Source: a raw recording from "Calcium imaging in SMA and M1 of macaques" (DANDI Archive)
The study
The authors image projection neurons in deep layers of the supplementary motor area (SMA) or primary motor cortex (M1) of four rhesus macaques, at rest or during arm reaching. They ask how activity differs between conditions, and whether cells are active in synchrony or in repeating sequences.

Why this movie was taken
It is one of many recordings, here from awake female macaque F, 5 years old, in SMA, at rest with no task or stimulus. AAV-delivered GCaMP6f, mainly in projection neurons, brightens as calcium rises with firing. A head-mounted one-photon miniscope views the tissue through an implanted gradient-index lens. Left: raw fluorescence, mostly out-of-focus glow. Right: same field, local dF/F above each pixel's 25th percentile in the clip, diffuse background removed, black 0 to white +6.6% (asinh scale). Bright spots there can be active neurons; fine speckle is noise; tissue movement can outline vessels or steady spots. 150 frames, 0 to 29.8 s, about 0.2 s apart; two raw frames averaged, pixels binned 4x4. The short excerpt was placed around one randomly chosen event from the authors' table and may be otherwise uneventful. No motion or bleaching correction; scale not recorded; the view may be rotated or mirrored.

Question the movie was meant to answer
Which spots, if any, change in brightness at rest, when, and do any change together?

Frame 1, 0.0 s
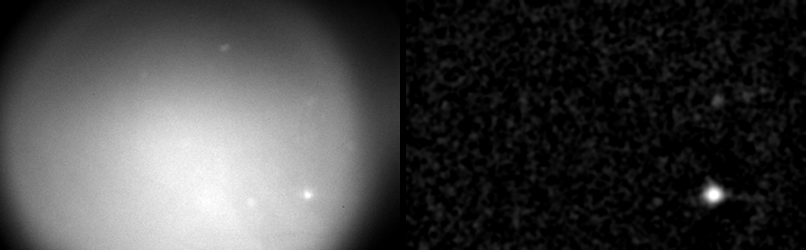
Projection neurons in the deep layers of SMA carry this cortex's output to other motor areas, the striatum, brainstem and spinal cord. Each spike opens voltage-gated calcium channels; calcium binds GCaMP6f, which brightens quickly, then dims over some hundreds of milliseconds to seconds as pumps and buffers clear the calcium, so a burst of spikes sums into one larger, longer transient. With the macaque resting, any firing here is spontaneous, driven by ongoing cortical and thalamic input, and the question is whether neurons fire alone or together.

One neuron is already in a high-calcium state as the clip opens: a compact spot far above its own low-activity level and also plain in the raw fluorescence. It has probably just fired a burst, though the onset came before the clip. A faint short spur from it could be a proximal dendrite or scattered light. A second, much weaker spot farther off may be another cell slightly above baseline. Other spots in the raw view, including one beside the active cell, show no clear elevation, so they are probably labelled cells at rest. The broad glow is out-of-focus fluorescence, likely including neuropil, and says little about single cells. Whether the two elevated spots are linked cannot be judged from one frame.

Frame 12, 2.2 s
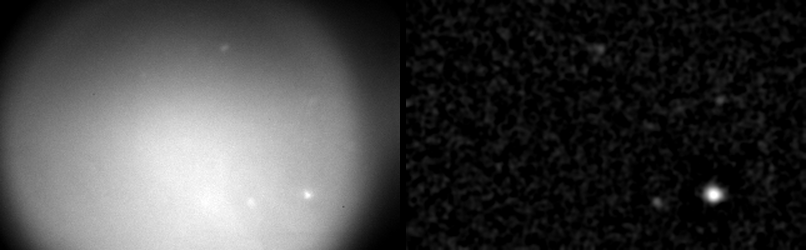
The bright neuron fires again on top of its earlier burst, and the weak distant cell rises with it. By 0.4 s the bright soma has gained calcium, as have two thin processes leaving it in different directions, one of them still visible at 1.0 s. This supports a neurite over scattered light for the earlier spur; they are probably dendrites invaded by back-propagating spikes. The longer-lasting one loses about three quarters of its signal between 1.0 and 1.4 s, while the soma's rim loses about a fifth. That is expected if thin processes, with more membrane per volume, clear calcium faster, though their weaker signal also reaches the noise sooner.

The distant cell roughly doubles by 0.4 to 0.8 s and shows a thin process of its own from 0.2 s, so it is a separate neuron and not light from the bright one. A diffuse source farther off also brightens faintly at 0.2 to 0.6 s. These rises fall within about 0.4 s of each other, so shared input is plausible, though one coincidence cannot show synchrony.

The neighbouring labelled cell switches on at 1.0 to 1.2 s, peaks near 1.4 s and is decaying by 2.2 s, probably after a few spikes. It starts at least 0.4 s after the others, too late for tight synchrony.

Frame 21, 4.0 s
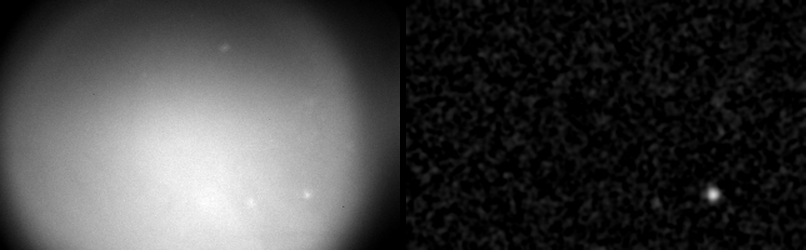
The bright neuron is now clearing calcium without a visible new burst: its soma dims steadily from 2.2 to 4.0 s with no second rise, and no process lights up again. It is still well above its low-activity level more than three seconds after its last clear rise. In other cortical recordings, GCaMP6f signals from one or a few spikes fade within about a second. The long tail therefore suggests a large calcium load, with pumps and buffers (including the indicator itself) slowing recovery, or sparse continued spiking too weak to give separate steps.

The neighbouring cell dims toward the noise by 4.0 s and the distant cell reaches it by about 3.4 s, so these three cells share a decline that reflects calcium clearance and not synchronous firing.

A faint spot farther off behaves differently: it brightens near 2.0 to 2.2 s, weakens, and brightens again at 3.2 to 3.4 s before it is lost. Two small rises at one place are more likely two brief calcium transients in a weak or out-of-focus cell than noise. Neither coincides with a fresh rise in the bright neuron.

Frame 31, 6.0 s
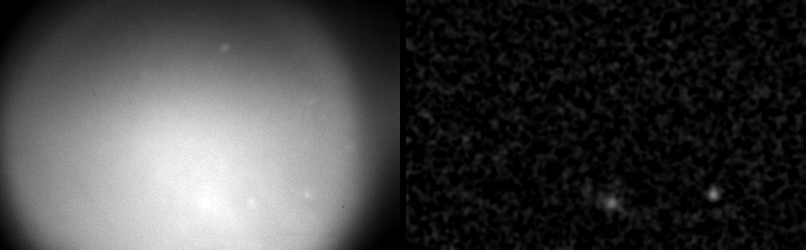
A new labelled neuron switches on between 5.8 and 6.0 s, well away from the bright neuron and beyond its neighbour. It sits on a spot already visible in the raw fluorescence, which also brightens. The bright neuron stays in place, arguing against tissue movement. The probable cause is a short spontaneous burst opening calcium channels. The soft halo suggests an out-of-focus soma or nearby neurites sharing the rise, and with the peak not yet seen, the burst's size is unknown.

One to two soma-widths from that site, a small elongated structure rises at 4.4 to 4.6 s and is gone by 5.0 s. It stays dark when the neuron fires at 6.0 s, and the neuron was dark during its rise, so it is more likely part of another cell than a dendrite of this one. Such a quick return suggests a small calcium load.

The bright neuron keeps dimming smoothly through both events, without a fresh rise, so they are not synchronous with any renewed firing there. The neighbouring cell stays near noise. So far, the activity after the first second looks sparse and staggered.

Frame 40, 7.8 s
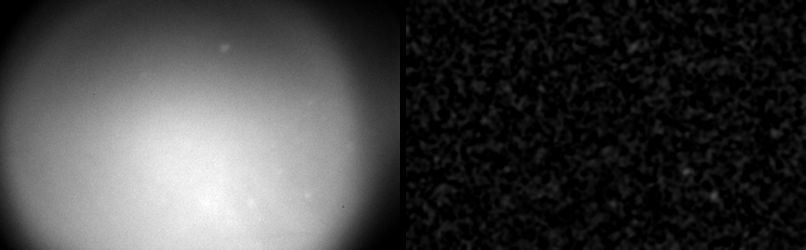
The neuron that fired near 6.0 s has largely finished a short transient. It peaks at about 6.2 s, falls to roughly half by 6.6 s and leaves only a faint remnant from 7.2 s. The quick fall suggests a brief burst with a modest calcium load. Its halo shrinks as the soma fades, so that light probably came from the same cell's calcium, as out-of-focus blur or nearby neurites.

The long-active bright neuron outlasts it, still slightly raised at 7.8 s but much dimmer. With no new step visible, it is probably still clearing its large early load, though sparse spikes could contribute.

A labelled cell far across the field brightens weakly from 6.8 s, peaks near 7.2 s and is still faint at 7.8 s, perhaps after a few spikes. A small site a few soma-widths from the bright neuron emerges at 7.6 to 7.8 s, just above noise; with no matching rise in that neuron, another cell or its process is more likely. These onsets are staggered, again without evidence of synchrony.

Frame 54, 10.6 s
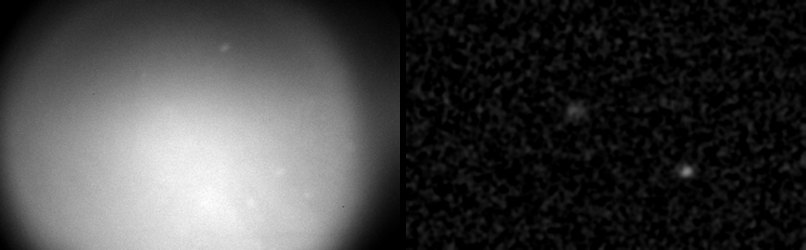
Two different neurons become clearly active at staggered times, after a nearly silent pause. The long-active bright neuron sinks into the noise between about 9 and 10 s without a fresh step, so its early calcium load has finally cleared or dropped below detection.

The small site near it peaks weakly around 8.2 s and is gone by 8.8 s. It then returns between 10.2 and 10.6 s as a compact, much brighter spot, now also visible in the raw fluorescence. This strengthens the reading of a separate cell, firing first weakly and then more strongly.

Farther off, a broad, soft-edged source switches on between 9.2 and 9.6 s and stays up through 10.6 s. It sits where the diffuse source brightened at 0.2 to 0.6 s, so it is probably the same out-of-focus neuron, perhaps with its neurites, active again. Its persistence suggests several spikes or slow clearance. The far labelled cell that flickered at 7.2 s also brightens weakly at 9.8 to 10.2 s, soon after it; shared input is possible, but both signals are small.

The compact spot and the diffuse source overlap at 10.6 s, but their onsets are at least 0.6 s apart, so this overlap is not evidence of synchronous firing.

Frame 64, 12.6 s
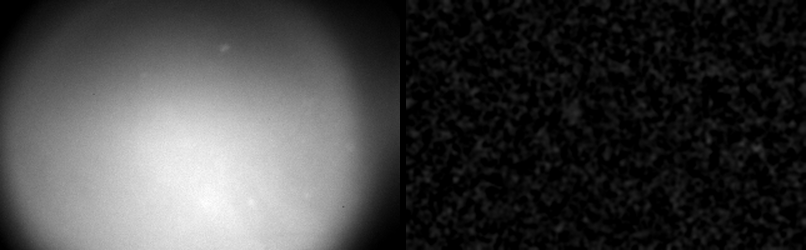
A third neuron, near the edge of the lens view, takes its turn as the two earlier signals fade. It is up by 11.0 s, peaks around 11.2 s and falls close to noise by 12.6 s, and its site also brightens in the raw fluorescence. The steady raw spots hold their positions, so this is a separate cell and not the earlier one displaced by tissue movement. The roughly 1.5 s transient suggests a brief spontaneous burst; its brightness is uneven on the way down, but the steps are too small to call renewed firing. The far labelled cell flickers again at 11.6 to 11.8 s, without a matching onset elsewhere.

The compact cell bright at 10.6 s is almost at noise by 11.0 s. Such rapid recovery points to a small calcium load, probably from only a few spikes. The diffuse source fades more gradually, leaving at most a faint trace after 11.6 s, as expected for calcium clearance without clear new firing.

The edge neuron rises as the compact cell falls, so the two do not fire synchronously, and one succession cannot establish a repeating sequence.

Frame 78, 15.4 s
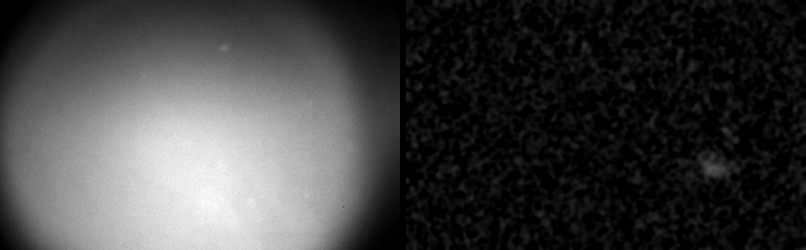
After about two seconds of near silence, a neuron or small group of processes beside the first bright neuron's site begins a new calcium rise. It is a faint, diffuse patch from about 14.8 s and clearly brighter by 15.4 s, so spontaneous spikes have probably opened calcium channels over that time. It lies more than two soma-widths from the first bright neuron, which stays dark, so it is a different source. No sharp raw spot marks the site and its edges are soft, which fits an out-of-focus soma, perhaps with nearby neurites. The steady labelled cells show no matching change, so a focus shift alone is unlikely.

A short streak beside it, seen only at 15.4 s, could be a dendrite of the same cell but is barely above noise. Two weak patches nearer the centre come and go at 13.8 to 14.2 s. One lies on the small structure that brightened at 4.4 to 4.6 s, so it may be that source active again; the other has no earlier match and is too brief to call firing with confidence.

The edge neuron stays at noise, so the new rise is not shared with it. Resting activity remains sparse and staggered; this transient's peak and size are still unknown.

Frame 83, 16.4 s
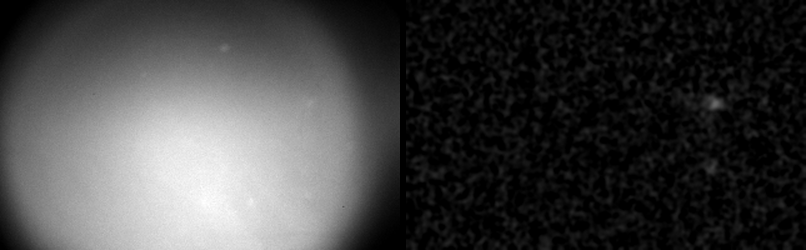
A compact neuron in the lens-edge part of the field switches on as the diffuse source clears its calcium. It is at most a trace at 16.2 s and distinct by 16.4 s, on a faint labelled spot in the raw fluorescence that also looks slightly clearer. Spontaneous spikes have probably opened its calcium channels, but the peak is not yet seen. It is not the edge neuron that fired near 11.2 s, which lies about six soma-widths away and stays dark. Its soma is centred about half a soma-width from the weak distant cell of the first seconds, so it is probably a close or overlapping neighbour of that cell.

The diffuse source was highest around 15.4 to 15.6 s, then fades in place to a weak remnant by 16.4 s. That modest transient suggests a small calcium load, or a larger one blurred by lying out of focus. The short streak beside it is gone by 15.6 s, so my suggestion of a dendrite gains no support and noise is likelier.

The compact cell's onset trails the diffuse source's by over a second, so their overlap reflects slow clearance rather than synchronous firing.

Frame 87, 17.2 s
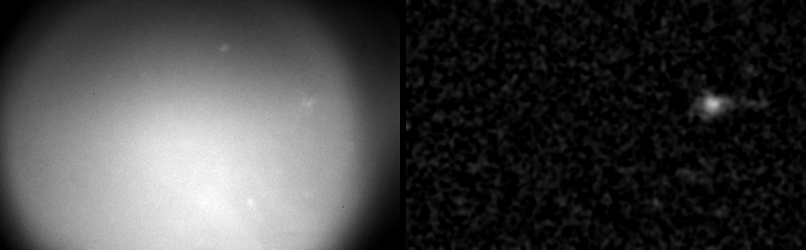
The compact neuron is still accumulating calcium, so it is probably firing a sustained burst rather than a few spikes. Its soma brightens progressively through 17.2 s, and its labelled spot becomes plain in the raw fluorescence. GCaMP6f responds to a single spike within about a tenth of a second in other cortical recordings, so a climb lasting some 0.8 s suggests repeated spikes whose calcium sums. A faint patch on its lens-edge side at 16.8 to 17.0 s resolves by 17.2 s into a thin process, probably a dendrite invaded by back-propagating spikes. It follows a different line from the process of the weak distant cell in the first second, which fits two overlapping neurons. The widening halo could be nearby neurites or scattered somatic light.

The diffuse source sinks toward noise without rising again, so it does not share this burst. Two cells seen before brighten weakly: the first bright neuron's neighbour at 16.8 to 17.0 s, and the small cell that was bright at 10.6 s at 17.0 to 17.2 s. They start 0.4 to 0.6 s after the compact neuron is first distinct; shared input is possible, but synchrony is not shown.

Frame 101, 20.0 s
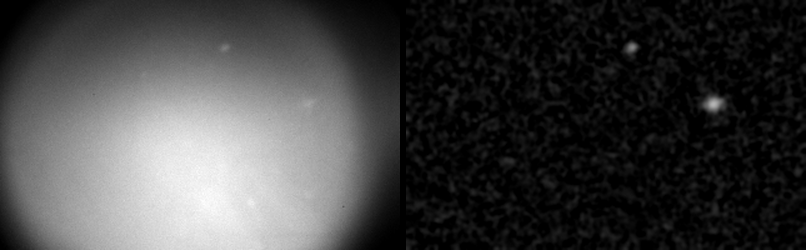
The compact neuron reaches the top of its burst and then begins clearing calcium. Its soma brightens until 18.2 to 18.4 s, roughly two seconds after onset, which strengthens the case for repeated spikes whose calcium sums. The thin process is clearest near that peak and close to noise by 19.6 s, when the soma still keeps about half of its peak signal and it remains well raised at 20.0 s. That matches the first bright neuron, and again fits a thin dendrite that clears faster or drops into noise sooner. The halo shrinks along with the soma, so much of it was probably scattered somatic light or fine neurites of the same cell.

The far labelled cell that flickered at 7.2 s, on a steady raw spot several soma-widths away, now switches on strongly between 19.0 and 19.6 s and is still high at 20.0 s. A second, larger response at the same place shows that one neuron can give transients of very different size. It starts while the compact neuron is already declining, so their overlap reflects slow clearance and not synchronous onset.

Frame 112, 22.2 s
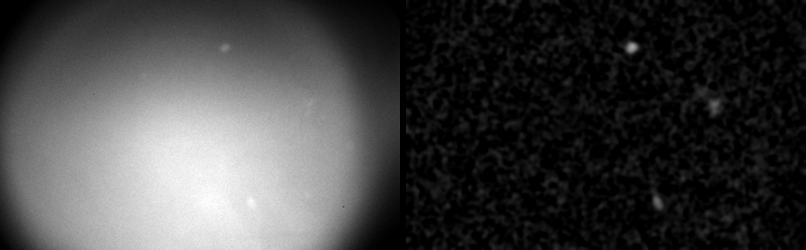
A small source, probably a second neuron, fires beside the compact neuron while that cell is still clearing calcium. The compact soma dims steadily to 21.2 s; then at 21.4 s a sharp spot appears on its flank, less than a soma-width from its centre, and shows separately in the raw fluorescence. It is about half gone by 21.8 s, so a few spikes probably caused it. A dendrite of the compact cell is possible, but its soma shows no clear fresh rise. Both sources are weak by 22.2 s.

The far labelled cell brightens further by 20.4 to 20.6 s and stays high to 22.2 s. Continued spiking that offsets calcium clearance is likely, and its onset remains separate from the new flank source.

At 22.0 to 22.2 s the first bright neuron's neighbour rises on its steady raw spot, far from both. It last fired clearly at 1.2 s. This is probably a new transient, since the other labelled spots hold their positions; the first bright neuron itself stays dark, so the two neighbours are not tied together. Activity remains staggered.

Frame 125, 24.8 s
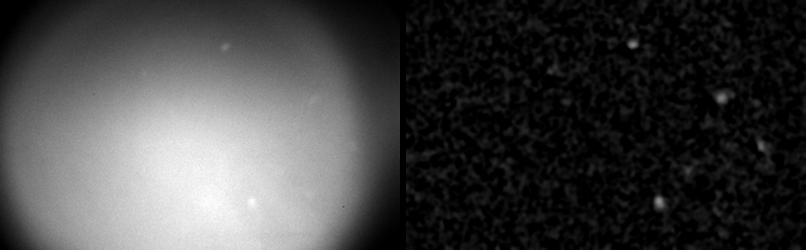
Three labelled cells switch on within about 0.6 s of each other. The neighbour of the first bright neuron leads at 22.0 to 22.2 s, the lens-edge cell follows by 22.4 s, and the site beside the compact neuron rises at 22.6 s. That last rise is centred on the weak distant cell of the first second, so that cell has probably fired again while the compact soma goes on fading. The labelled spots hold position then, so real firing is likely. The last two onsets lie about 0.2 s apart, making a good candidate for shared input, but one grouping cannot show synchrony. Both are much weaker by 23.8 s.

Two small sources then fire alone and briefly: one nearer the middle of the field at 23.4 s, and at 24.2 s, more strongly, the site that brightened at 4.4 to 4.6 s, which is gone by 24.6 s. The far labelled cell dims slowly as calcium clearance overtakes any firing, while the neighbour brightens again from 24.4 s, probably from renewed spikes.

At 24.8 s several spots look brighter together, but the distant and edge sites are shifted and bordered by dark crescents. Tissue movement probably contributes, so this is not evidence of synchronous firing.

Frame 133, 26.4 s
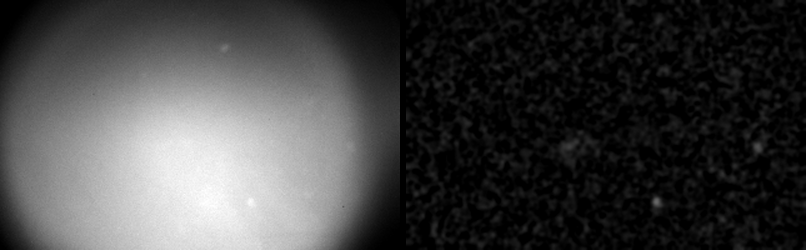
Two labelled neurons probably carry real calcium signals through the tissue movement. The first bright neuron's neighbour was already rising at 24.4 s, before anything moved, and stays high. The lens-edge cell strengthens between 24.8 and 25.4 s even when its displaced spot is followed, so it has probably fired again, although a small focus change could add to it. Both remain raised after the dark borders fade by 25.6 s, then dim gradually to 26.4 s, as expected when pumps and buffers clear calcium after spikes.

The rest of the group brightening at 25.0 s is weaker evidence of firing. Labelled spots shift together by up to about a quarter of a soma-width and then return. The spot beside the compact neuron lies next to a dark zone and is little brighter in the raw fluorescence than just before, so displacement explains most of it. The far labelled cell shows no new rise; it goes on fading toward noise. The small cell that fired at 10.6 s brightens for only a few frames, and movement cannot be excluded there. This shared rise therefore cannot establish synchrony.

At 26.4 s, a diffuse patch appears toward the middle of the lens field. With no sharp raw spot, it could be an out-of-focus neuron or local neuropil beginning to respond, but one frame cannot confirm it.

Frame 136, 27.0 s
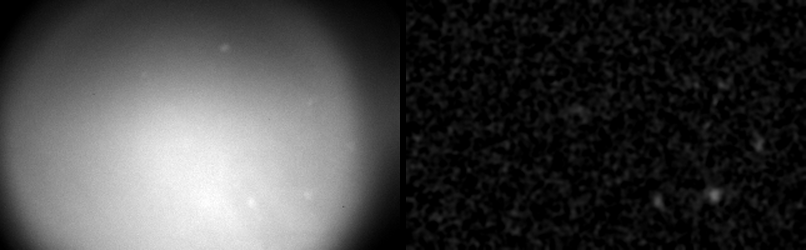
The first bright neuron probably fires again: a labelled soma at its site switches on between 26.8 and 27.0 s, after being dark since about 10 s. Its faint raw spot becomes plainer while the steady labelled spots hold position, so spikes have probably raised its calcium, and tissue movement is a less likely cause. The abrupt rise fits GCaMP6f responding to a short burst, but the peak is not yet seen. The compact neuron lies about nine soma-widths away and stays dark, so this is not that cell.

The two older sources do not share the onset. The neighbour is dimmer by 27.0 s, consistent with calcium clearance, while the edge cell stays weakly raised and looks slightly elongated.

The diffuse patch at 26.4 s is gone by 26.8 s, so it does not develop into a sustained response. A faint patch at 27.0 s lies elsewhere, at the place of the diffuse source active around 10 s, so it may be that source responding weakly at the same time; with so small a signal, co-activation is only a possibility. Small marks near the bursting neuron's side of the field are too close to noise to call firing.

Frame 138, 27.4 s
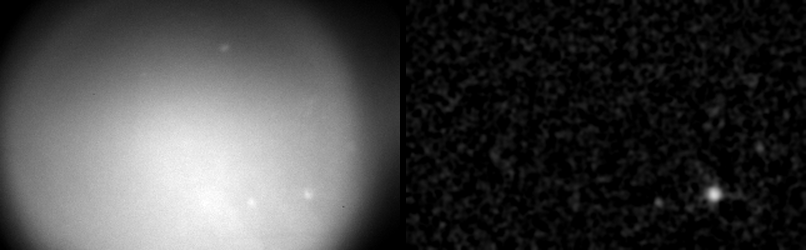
The first bright neuron keeps accumulating calcium, so it is probably firing a burst of several spikes rather than one brief event. Its soma brightens at each step from 27.0 to 27.4 s, and its labelled spot becomes sharp and plain in the raw fluorescence without moving. A climb of at least 0.4 s suggests that calcium from successive spikes is adding up, and the peak may still lie ahead.

A faint extension toward the middle of the lens field appears at 27.2 s and persists at 27.4 s, and another reaches toward the lens edge, growing over the same frames. Both follow the lines of the two processes that lit up with this soma at 0.4 s. The lens-edge one is clearly above noise at 27.4 s, the other only marginally. They are probably the same dendrites, again invaded by back-propagating spikes, which also supports the same cell firing twice.

The neighbour goes on clearing calcium, and the lens-edge cell stays weak. Neither shares the rise, so among the clearly active cells this burst looks like one neuron acting alone.

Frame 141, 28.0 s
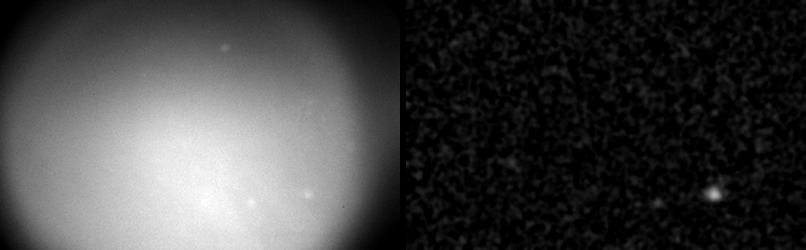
The bursting neuron reaches its calcium peak around 27.4 to 27.6 s and then begins to clear it, so pumps and buffers now outpace any remaining spike-driven entry. Its soma dims modestly by 28.0 s but stays well raised. The lens-edge extension fades faster, halving by 27.6 s and reaching noise by 28.0 s. That repeats the order seen in the first second and fits a thin dendrite clearing sooner, although its weak signal also meets the noise sooner.

The small source on the compact neuron's flank, last seen at 21.4 s, fires briefly again. After at most a faint trace at 27.4 s, it is sharp at 27.6 s and appears as a raw spot while the other labelled cells hold position. It falls by about half by 27.8 s and is at noise by 28.0 s, fitting one or a few spikes. The compact soma is dark throughout, so this is probably a separate neuron and not a dendrite of that cell. Its onset trails the burst's by over 0.4 s, so only their decay overlaps.

The lens-edge cell sinks into noise, and the neighbour stays weak.

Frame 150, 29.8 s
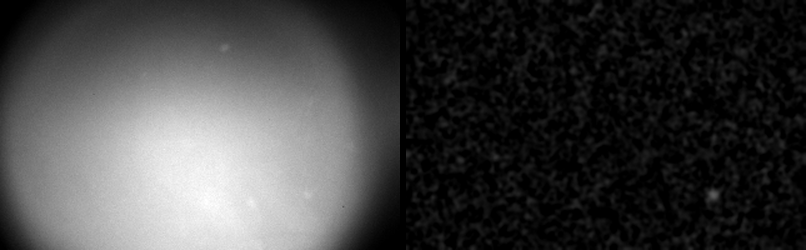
The bursting neuron spends the last two seconds clearing calcium, with no sign of a second burst. Its soma falls to about half in the first second after its peak, then dims gradually through 29.8 s without a clear new step, and its raw spot fades back toward the surrounding glow without moving. It is still raised more than two seconds after its peak, as it was after its first burst and as the compact neuron was. That again fits a large calcium load from several summed spikes, removed slowly by pumps and buffers, although sparse spikes could prolong it.

Only small signals appear elsewhere. At 29.2 to 29.4 s the cell that fired at 10.6 s and the diffuse source active around 10 s brighten weakly at their known sites, while the neighbour hovers near noise. These may be small transients close in time, but they are too brief and faint to count as a joint event.

Over the clip, most clear transients have staggered onsets. The rise shared by the first bright neuron and the distant cell in the first second, and the grouped onsets at 22.2 to 22.6 s, remain the best hints of shared input; 30 seconds is too short to exclude rare synchrony or repeating sequences.

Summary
SMA projection neurons admit calcium when they spike; GCaMP6f reports it, and bright transients fade as pumps and buffers clear it. At rest, a few neurons fire in mostly staggered transients. One neuron is active at 0.0 s, gains more calcium by 0.4 s together with a weak distant cell, and fades over about ten seconds. Brief transients follow in its neighbour (1.2 s) and other cells (about 4.5, 6, 10.6 and 11.2 s), with diffuse sources near 10 and 15.5 s. A compact neuron, overlapping the distant cell, bursts from 16.4 s, peaks near 18.3 s and clears slowly. A far labelled cell, only flickering before, is strongly active from about 19.6 s. At 22.0 to 22.6 s the neighbour, the lens-edge cell and the distant cell switch on in turn. Around 24.8 to 25.2 s, tissue movement confuses a group brightening.

The final burst rises by 27.0 s and peaks near 27.5 s. Its soma and processes match the first bright neuron, so that neuron probably fired again.

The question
Partly answered. Individual changes are clear: the first bright neuron at 0.0 s and again at 27.0 to 29.8 s, the compact neuron at 16.4 to 24 s, the far cell at 19.4 to 25 s, the neighbour at 1.0 to 4 s and again from 22.0 s, and several briefer cells. Some small sites repeat, such as one at 4.6 and 24.2 s and one on the compact neuron's flank at 21.4 and 27.6 s. Most clear onsets are separated by 0.4 s or more. The best candidates for firing together are the first bright neuron and the distant cell at 0.2 to 0.6 s, with a faint diffuse source, and the lens-edge and distant cells at 22.4 to 22.6 s. At 25 s the edge cell and the neighbour probably carry real calcium, but the rest of the group rise is mostly displacement. No repeating sequence is visible, but 30 seconds, 0.2 s sampling and no motion correction cannot exclude one, or rare synchrony. Silence also proves little: in mouse cortex, population imaging with GCaMP6 detected only a minority of one- and two-spike events (PMC8060029).

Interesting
First, one neuron bursts twice, some 27 s apart, and the far cell gives both flickers and a long strong response, while many cells give only small transients. This could mean that a minority of cells dominates resting output, or that expression and focus favour them. Confidence in the repeat is high, in the cause low. Longer, motion-corrected recordings with cell tracking and expression estimates would test it.

Second, thin processes light up with the soma in the large bursts (0.4 to 1.0 s; 17.2 to 19 s; weakly at 27.4 s) and fade sooner. Over 18.2 to 19.6 s the compact neuron's process loses most of its signal while its soma keeps about half. They are probably dendrites carrying back-propagating spikes and clearing calcium faster. Confidence is moderate, because weak signals also reach noise sooner. Two-photon imaging of soma and dendrite would compare decay at matched signal-to-noise.

Third, three sources share little more than one soma-width: the distant cell, the compact neuron and the flank source. Each is active at times when the others are not rising, and the distant and compact cells have processes on different lines, so they are probably separate neurons stacked in depth. Treating them as one spot would invent links between their events. Confidence is moderate; imaging with optical sectioning would settle it, and cross-correlation against time-shuffled events over a long session would test whether the distant cell shares input with the first neuron.

